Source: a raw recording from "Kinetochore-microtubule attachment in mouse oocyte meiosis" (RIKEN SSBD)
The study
The authors ask how the stability of kinetochore-microtubule attachments is regulated in space and time during meiosis I in mouse oocytes, including the roles of bivalent stretching, Aurora B/C kinase and kinetochore phosphorylation.

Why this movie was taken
It is one of several recordings of oocytes expressing two kinetochore markers; others cover about 5-6 h of meiosis I or are filed as meiosis II. Left: Hec1-mEGFP (green, outer kinetochore) and tdTomato-CENP-C (magenta, inner kinetochore), a maximum projection of 17 planes 1.5 µm apart. Right: transmitted light, middle plane only. "Nuf" in the file name may mean Nuf2 was co-expressed; this is not stated. No drug treatment is stated. The folder says the first 5 h of meiosis I, but the stage at frame one is not recorded. There are 16 frames about 19.5 min apart, 0 to 292.2 min from the first frame; 2 are missing and black. Field 27 µm, 0.060 µm per pixel. Depth is lost in the projection, and fast movements fall between frames. Whole-field jumps are probably re-centring. Contrast is fixed per channel for this movie, so a weak channel can show mostly background; bleaching is uncorrected.

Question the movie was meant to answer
Where are the outer and inner kinetochore markers relative to each other and to the chromosomes, and does this change during this period of meiosis I? (Inferred from the markers and file name.)

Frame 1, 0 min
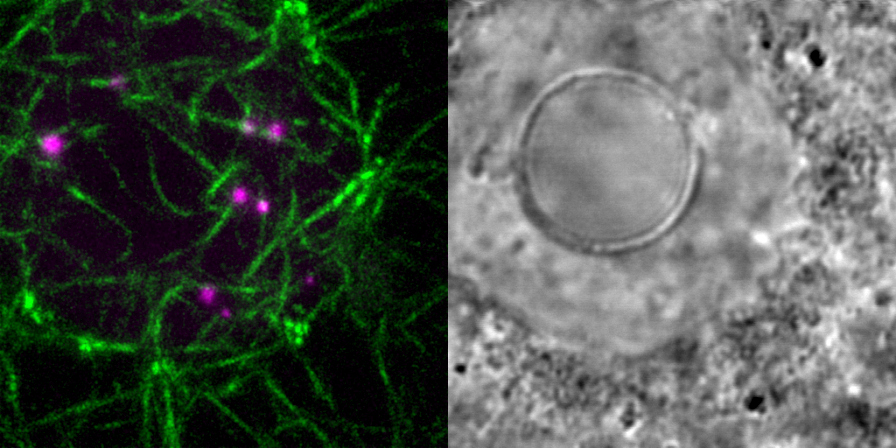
This mouse oocyte is in late prophase of meiosis I, with its nucleus, the germinal vesicle, still intact; whether it has already left prophase arrest cannot be seen. In transmitted light, smooth nucleoplasm meets granular cytoplasm at a clear border and holds one nucleolus about 10 µm across. After nuclear envelope breakdown, microtubules normally build a spindle around the bivalents (paired homologous chromosomes). Kinetochores then capture microtubules: CENP-C anchors the inner kinetochore to centromeric chromatin, and Hec1, in the Ndc80 complex with Nuf2, binds microtubules at the outer face. The movie asks where these two layers sit relative to each other and how that changes as attachments form.

At present the two layers are not assembled together. CENP-C marks centromeres as about nine spots, several beside the nucleolar rim. There are far fewer than the 40 chromosomes, so centromeres are probably clustered, though faint ones could be missed. A weaker, even CENP-C haze fills the nucleus and stops at its border, so the oocyte also holds a free nuclear pool. Hec1 forms no matching foci; it decorates filaments, most likely cytoplasmic microtubules bound by excess expressed protein. These radiate from bright foci along the nuclear border, probably microtubule-organising centres. Filaments that seem to cross the nucleus probably run over or under it, overlaid by the projection, so their few overlaps with CENP-C are not evidence of attachment.

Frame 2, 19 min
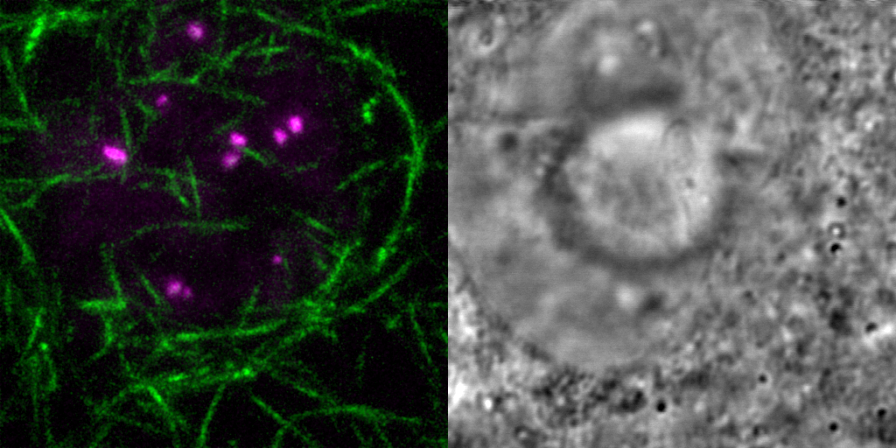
The oocyte has probably not yet broken down its nuclear envelope, but it has begun to build outer kinetochores. Smooth nucleoplasm still meets granular cytoplasm at a clear border on one side. The nucleolus has lost its sharp rim, but its broad dark halo suggests a focus shift, so this is not good evidence that it is dissolving.

Hec1 now forms small, weak foci on most CENP-C spots, where it was not enriched at the start. They are fainter than the filaments but match the shape and place of the centromeres, including some with no filament nearby. So Hec1 probably reaches centromeres inside the nucleus in the last minutes of prophase, as Ndc80 does in cultured human cells (PMC10206188); a nuclear envelope already leaking elsewhere is the alternative.

CENP-C changes too. Its even nuclear haze has become patchy, with brighter strands and dark gaps, as expected if the free pool is starting to settle on condensing chromatin. Several close centromere pairs are recognisable but moved or turned relative to one another, and one additional spot has appeared, perhaps from outside the earlier imaged volume. That fits gentle nuclear movement or rotation rather than spindle forces.

Hec1-decorated microtubules have reorganised or come into view differently. Fewer radiate from bright foci, and more run as curved bundles along the nuclear surface, as though the intact nucleus shapes their paths.

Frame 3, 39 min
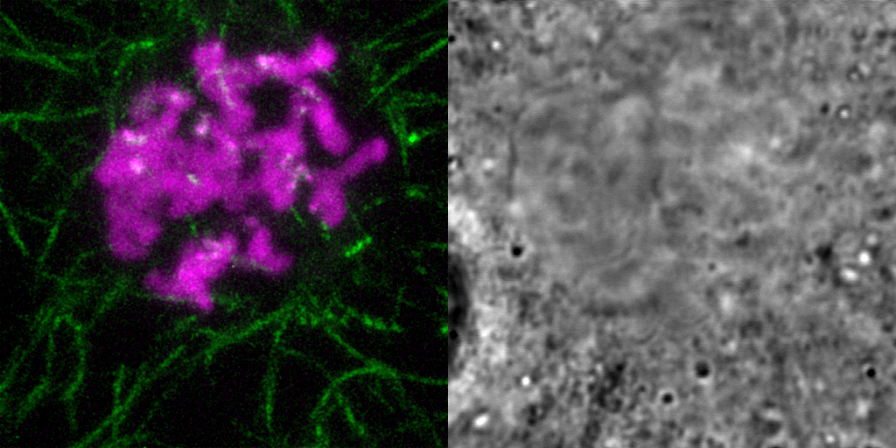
The oocyte has very probably broken down its nuclear envelope within this interval, exposing its chromosomes to the cytoplasm. The nucleolus and the sharp nuclear border are gone, and condensed chromosomes lie crowded in a region about 17 µm across. CENP-C now outlines whole chromosome bodies, and the nuclear haze between them has largely gone. The pool was already inside the nucleus, so it has probably moved onto condensing chromatin along the arms rather than entering from the cytoplasm, perhaps because cell-cycle kinases change its binding. Weak arm signal need not mean ectopic kinetochores.

Hec1 continues to gather on the chromosomes as small foci and short streaks, several overlapping the brighter CENP-C spots. This extends the outer kinetochore assembly that began before breakdown. CENP-C centromeres are hard to pick out against the bright arms, and some Hec1 streaks could be overlying microtubules.

No bipolar spindle is visible: Hec1-decorated microtubules remain mostly around the chromosomes, with only short pieces among them. A diffuse Hec1 haze, nearly twice that of the surrounding cytoplasm, lies among the chromosomes and could include soluble protein or weakly labelled microtubules. Stable attachment cannot be inferred.

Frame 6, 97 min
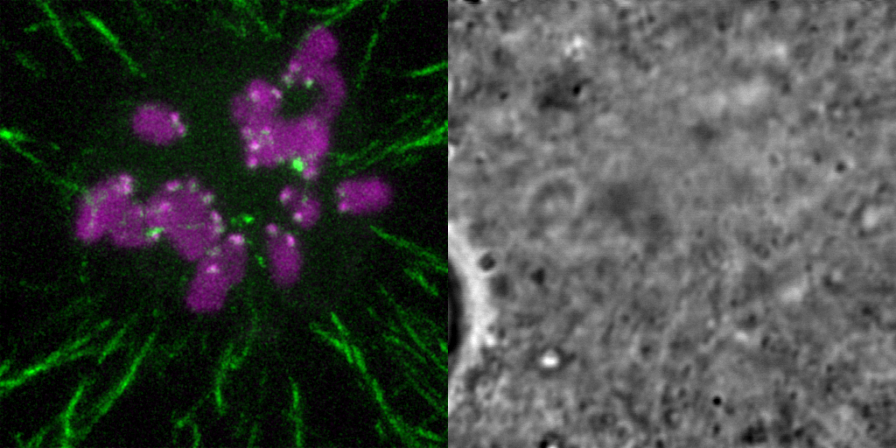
The bivalents have condensed into compact, smoother bodies and partly separated, as the oocyte goes from envelope breakdown into early prometaphase. Several now stand alone while others still touch, and the middle of the group has opened. The two missing frames hide how quickly this happened.

Outer kinetochore assembly is now much clearer: Hec1 foci coincide with most of the discrete CENP-C spots. The slight side-by-side look has the same direction at every centromere, so it is a channel offset rather than the separation of the two layers. CENP-C stands out better at centromeres because arm signal has fallen by about 40% while the centromeric spots keep their brightness. CENP-C has therefore probably left the arms; bleaching would dim both, and condensation would concentrate it.

Isolated bodies carry two spots about 1 µm apart at one end. These are probably the two homologous centromeres, lying side by side as in the compact bivalents described early in mouse oocyte meiosis (PMC3659288), not at opposite ends as in a stretched one. Many face the open centre, perhaps because microtubules there are beginning to engage kinetochores.

Bright Hec1 clumps near the centre mostly lack matching CENP-C, so they are probably microtubule fragments or organising centres. Cytoplasmic microtubules run more radially, mostly ending short of the chromosomes. A diffuse Hec1 haze about twice that outside fills the chromosome region and may be a weakly labelled microtubule ball. No poles are evident, so early or lateral contacts are possible, but stable end-on attachment is not shown.

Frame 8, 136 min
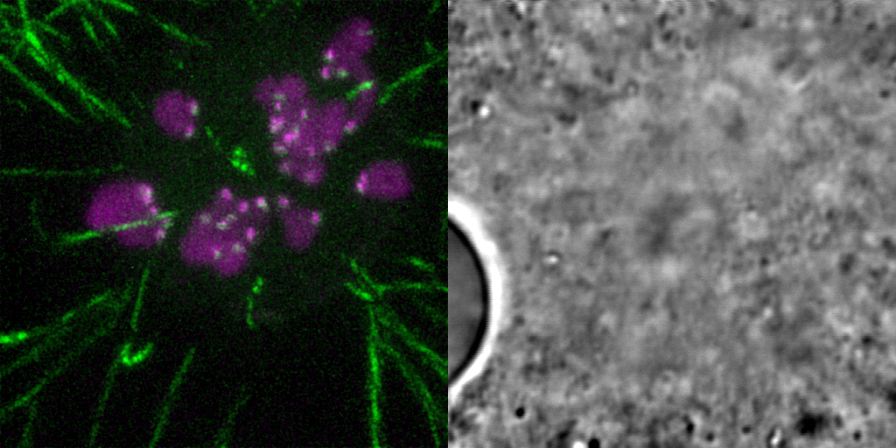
The bivalents have settled into a radial arrangement: those standing alone around the group keep their centromeric ends toward the open centre and their arms outward. This orientation was already present at 97 min and has persisted, so it is unlikely to be chance. A microtubule ball at the centre could produce it by holding kinetochores and pushing arms away. In other mouse oocyte work, an apolar spherical spindle forms first, and chromosomes travel over its surface to form the prometaphase belt (PMC12457643). Here Hec1 shows only a diffuse haze at the centre, with a granular, CENP-C-free clump, so the ball is inferred rather than seen; Hec1 may label such microtubules poorly.

Hec1 foci still coincide with CENP-C spots. Two isolated bivalents' centromere pairs have widened steadily, from about 1.3 to 2.1 µm and from about 0.9 to 1.5 µm, while a third's has narrowed from about 0.9 to 0.6 µm. Pulling on homologous kinetochores could widen a pair, but rotation could explain all three, so bivalent stretching is not established. A long Hec1 filament crosses one chromosome body near its centromeres, but may only overlie it.

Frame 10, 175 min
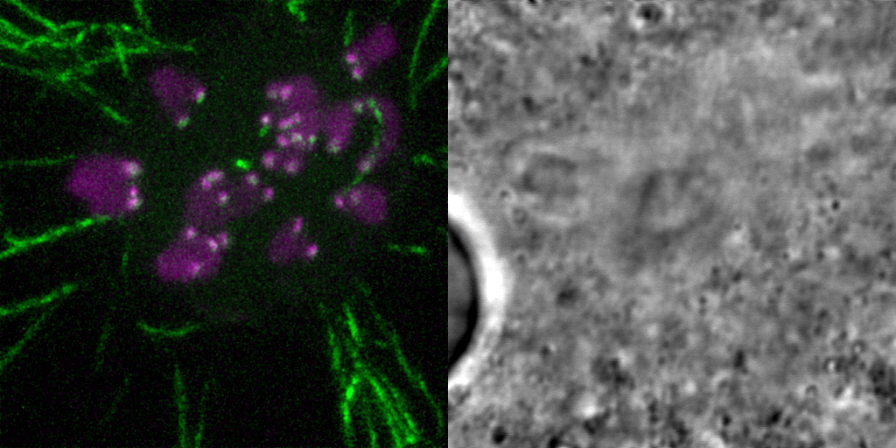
The kinetochores are probably under pulling forces, but without clear bipolar alignment. Several isolated bivalents are tapered, with centromeres at the narrow, inward-facing end. On one, a spot containing both markers now projects on a thin neck toward the centre, where it had sat flush with the body at 136 min, and its pair has widened from about 0.6 to 1 µm. Microtubules pulling on that kinetochore would explain the shape, although rotation could contribute. Another pair has widened from about 1.5 to 1.8 µm. The widest one rose from about 2.1 to 2.5 µm at 156 min and then fell to about 1.8 µm, so the separation does not simply build up and stretching remains unproven. The lower cluster has largely split into two bodies, as crowded bivalents sort into separate positions.

Hec1 and CENP-C still coincide at most centromeres. A Hec1 filament now follows the inner edge of a curved chromosome with spots of both markers near both ends, almost 4 µm apart. This may be a bivalent whose homologous centromeres are already far apart, bent around the centre; the filament could be a lateral contact or only projection overlap. The filament that crossed another chromosome has left its body, which argues against stable attachment there. The central Hec1 clump has shrunk to a small focus.

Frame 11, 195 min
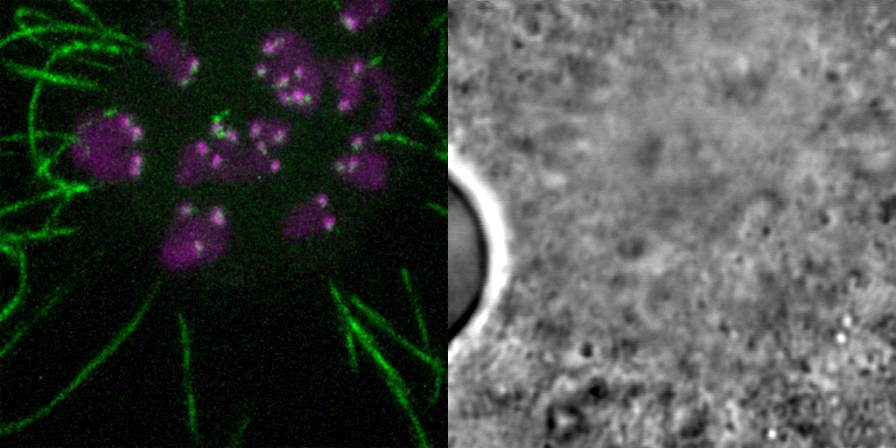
The bivalents are still in prometaphase and have not gathered into a metaphase plate. Most keep their places relative to one another, so they are probably held in a common structure rather than drifting freely. The upper cluster has opened a gap, separating one compact body from the centromeres below it.

Kinetochore geometry remains changeable. Three isolated bivalents' pairs have all narrowed, from about 1.8 to 1.3 µm, 1.8 to 1.5 µm and 1.0 to 0.8 µm. This fits rotation or relaxing tension, not steady stretching. Hec1 and CENP-C still coincide at most centromeres.

The Hec1 filament along the curved chromosome is gone, so it was either a brief lateral contact or projection overlap. Cytoplasmic microtubules are about as abundant as at 175 min and still lie mostly outside the chromosome region. Inside it, a diffuse Hec1 haze and relatively smooth cytoplasm cover roughly the same area, as expected for a weakly labelled spindle that keeps organelles out, but no poles are visible. A Hec1 clump now lies beside two centromeres, perhaps the earlier central focus displaced.

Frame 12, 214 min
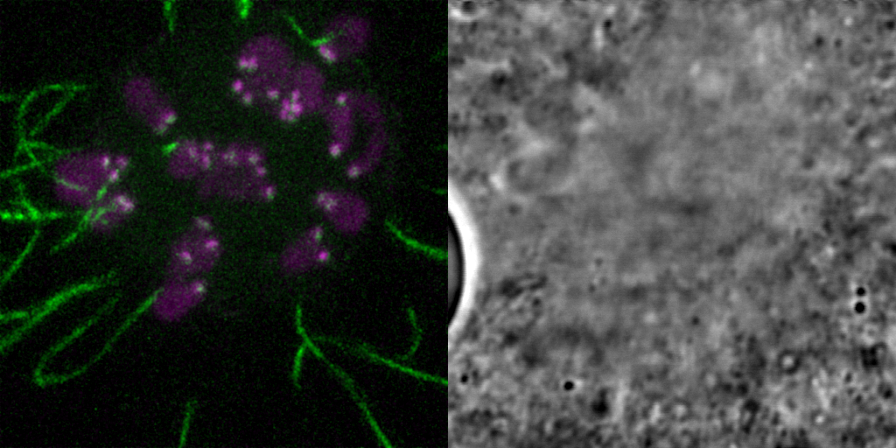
The bivalents are still sorting within prometaphase, roughly three hours after envelope breakdown, with no metaphase plate. Two groups have resolved further: the left-hand group now shows two adjoining bodies, each with its own centromeres, and the lowest body has lengthened into two lobes. Individual bivalents may be separating, or turning so that the projection no longer stacks them.

Most isolated bivalents still point their centromeres inward, which again suggests a shared structure organises them. One has kept its pair about 1.5 µm apart and another has narrowed from about 1.3 to 0.8 µm, so there is no sign of progressive stretching. The curved chromosome keeps a centromere with both markers at its tapered lower end.

Hec1 still coincides with CENP-C, though their relative brightness differs between the two spots of a pair, which are probably the homologous centromeres. Cytoplasmic Hec1 filaments have begun to thin, losing about a quarter of their total length. Some now pass beside centromeres in the left-hand group and at the uppermost bivalent. These could be lateral contacts, but earlier crossings did not last, so overlap remains as likely.

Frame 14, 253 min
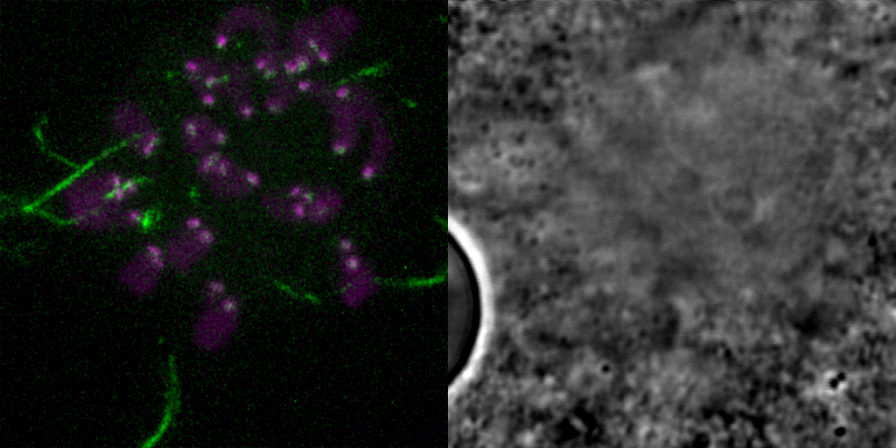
The bivalents are spreading into a wider ring around an open centre, still with no edge-on plate; the outline around the group has grown by nearly a fifth since 214 min. The upper cluster has loosened into separate chromosomes, including an arched one, and the central row has split. The lower-right bivalent has moved outward and become teardrop-shaped, with both centromeres along its inward-pointing tip. Pulling on kinetochores while arms are pushed outward could explain this. Its pair narrows from about 1.5 to 1.1 µm, so no progressive stretching shows. In other mouse oocyte work, bivalents gather at the rim of the future spindle equator as the prometaphase belt before they stretch (PMC12457643). This ring could be that belt seen down the spindle axis; even a plate could look like this, with stretch hidden in depth.

Cytoplasmic Hec1 filaments persisted at 234 min, then lost more than half of their total length. Because the remaining ones are still bright, bleaching alone is unlikely; disassembly, reorganisation or a focal shift could contribute. Hec1 still coincides with CENP-C at most centromeres with little change in strength, so kinetochore Hec1 outlasts this loss. A filament now reaches the upper-left bivalent's centromeres, perhaps a lateral contact or overlap.

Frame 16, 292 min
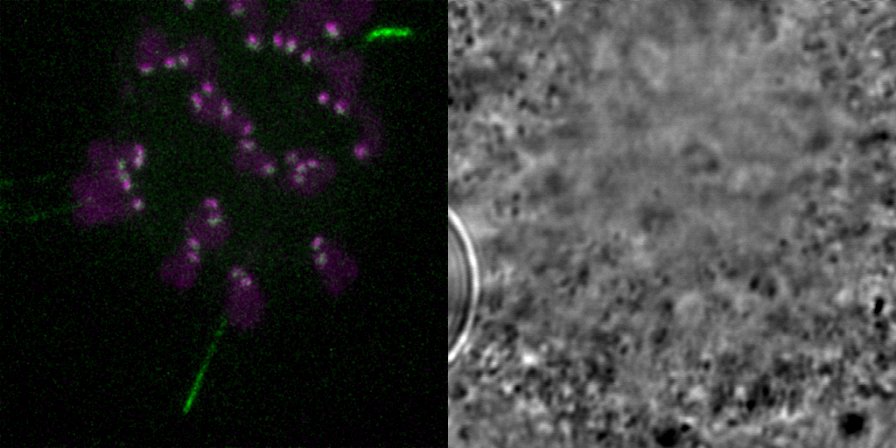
The bivalents remain in an open ring, with no edge-on plate and no homologue separation by the end of the movie, although the top of the group now leaves the field. This is about 4.4 h after envelope breakdown; mouse oocytes in other work have a stable bipolar spindle after 3.4 ± 1.3 h (PMC7253481), so this one may be slow or its spindle may point along the line of sight. The upper-left bivalent has joined its neighbour in the left-hand group, and their centromeres now line the inner edge, arms outward. Across from them, other centromeres form a diagonal row, with a wider gap between. The outer bivalents place their centromeres on the margin of the diffuse Hec1 haze and their arms beyond it, which suits an unseen spindle holding kinetochores inward while arms are pushed out. The lowest and lower-right bivalents' pairs stay about 1 µm apart, so progressive stretching remains unproven in this projection.

Cytoplasmic Hec1 filaments have nearly gone, and the clump beside the left-hand group has disappeared. One remaining filament has straightened and meets the lowest bivalent's arm end, away from its kinetochores, so it is not evidence of attachment. Hec1 still coincides with CENP-C at most centromeres, so the two markers stayed together while the bivalents rearranged.

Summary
The mouse oocyte enters meiosis I by starting outer kinetochore assembly, breaking down its nucleus, and arranging its bivalents around an open centre. At 0 min the germinal vesicle was intact. CENP-C marked a few, probably clustered, centromeres and also filled the nucleus evenly, while Hec1 decorated filaments, most likely cytoplasmic microtubules, and formed no matching foci. At 19 min, with the nuclear border still visible, weak Hec1 foci lay on most centromeres and the CENP-C haze had become patchy. Breakdown very probably followed between 19 and 39 min, when the nucleolus and border disappeared and CENP-C coated whole chromosomes. By 97 min the bivalents were compact and partly separated, and Hec1 coincided with most discrete CENP-C spots. From 97 to 292 min many centromeres faced inward and arms outward, with some bodies tapered by 156-175 min. An unseen spindle, perhaps the diffuse Hec1 haze, probably pulls kinetochores inward while arms are pushed out. The bivalents spread into a wider ring by 253 min, while Hec1 filaments became sparse. No edge-on plate or homologue separation appeared by 292 min.

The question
Partly answered. The main change is Hec1's arrival: it was not enriched at CENP-C spots at 0 min, was weakly present on most of them at 19 min, before clear breakdown, and was paired with CENP-C at most centromeres from 97 to 292 min. A second oocyte shows the same early arrival with its nucleus still sharp. CENP-C went from centromeric spots plus an even nuclear pool (0 min) to whole-chromosome signal (39 min); arm signal then fell to about a fifth by 253 min while centromeric spots kept their brightness. Both markers lay mainly at inward-facing chromosome ends. The movie does not resolve the distance between layers: a fixed channel offset of about 0.14 µm, the same in other oocytes, explains the side-by-side look, and no consistent outward shift of Hec1 remains in the projection. Centromere-pair spacing on isolated bivalents rose to as much as 2.5 µm at 156 min and was about 1 µm by 292 min, so lasting stretching is not shown, and attachment stability is not tested. One other oocyte had clearly stretched, parallel bivalents by about 195 min, so this one was slower or was viewed nearer to its spindle axis.

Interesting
1. Hec1 filaments largely spare the chromosome region and nearly vanish by 292 min, while kinetochore Hec1 holds steady. Two other oocytes also lose them, one earlier, so the loss is probably biological. In a recording at about 5-6 h, only a diffuse Hec1 haze fills a spindle whose fibres show in transmitted light. Kinases near chromosomes, perhaps Aurora B/C, might weaken Hec1's microtubule binding, or the filaments may be stabilised by overexpression. The pattern is clear, the cause speculative. Test: co-image tubulin, lower Hec1 expression, inhibit Aurora, and compare non-phosphorylatable Hec1.

2. A nuclear CENP-C pool settles on chromosome arms around breakdown and then leaves them, while centromeric CENP-C persists; two other oocytes do the same. Because centromeres do not dim, bleaching alone is unlikely, so release from arms is the best reading. The coating is certain, its meaning uncertain. Test: endogenous CENP-C staining, a separate DNA marker, and photobleaching recovery.

3. Centromeres face inward through almost 200 min of rearrangement, so inward kinetochore pull and outward arm push may coexist before biorientation. I am fairly confident of the orientation, less of the forces; a belt or plate seen down the spindle axis remains possible. Test: faster three-dimensional imaging with tubulin, depolymerising microtubules, or blocking chromokinesins.

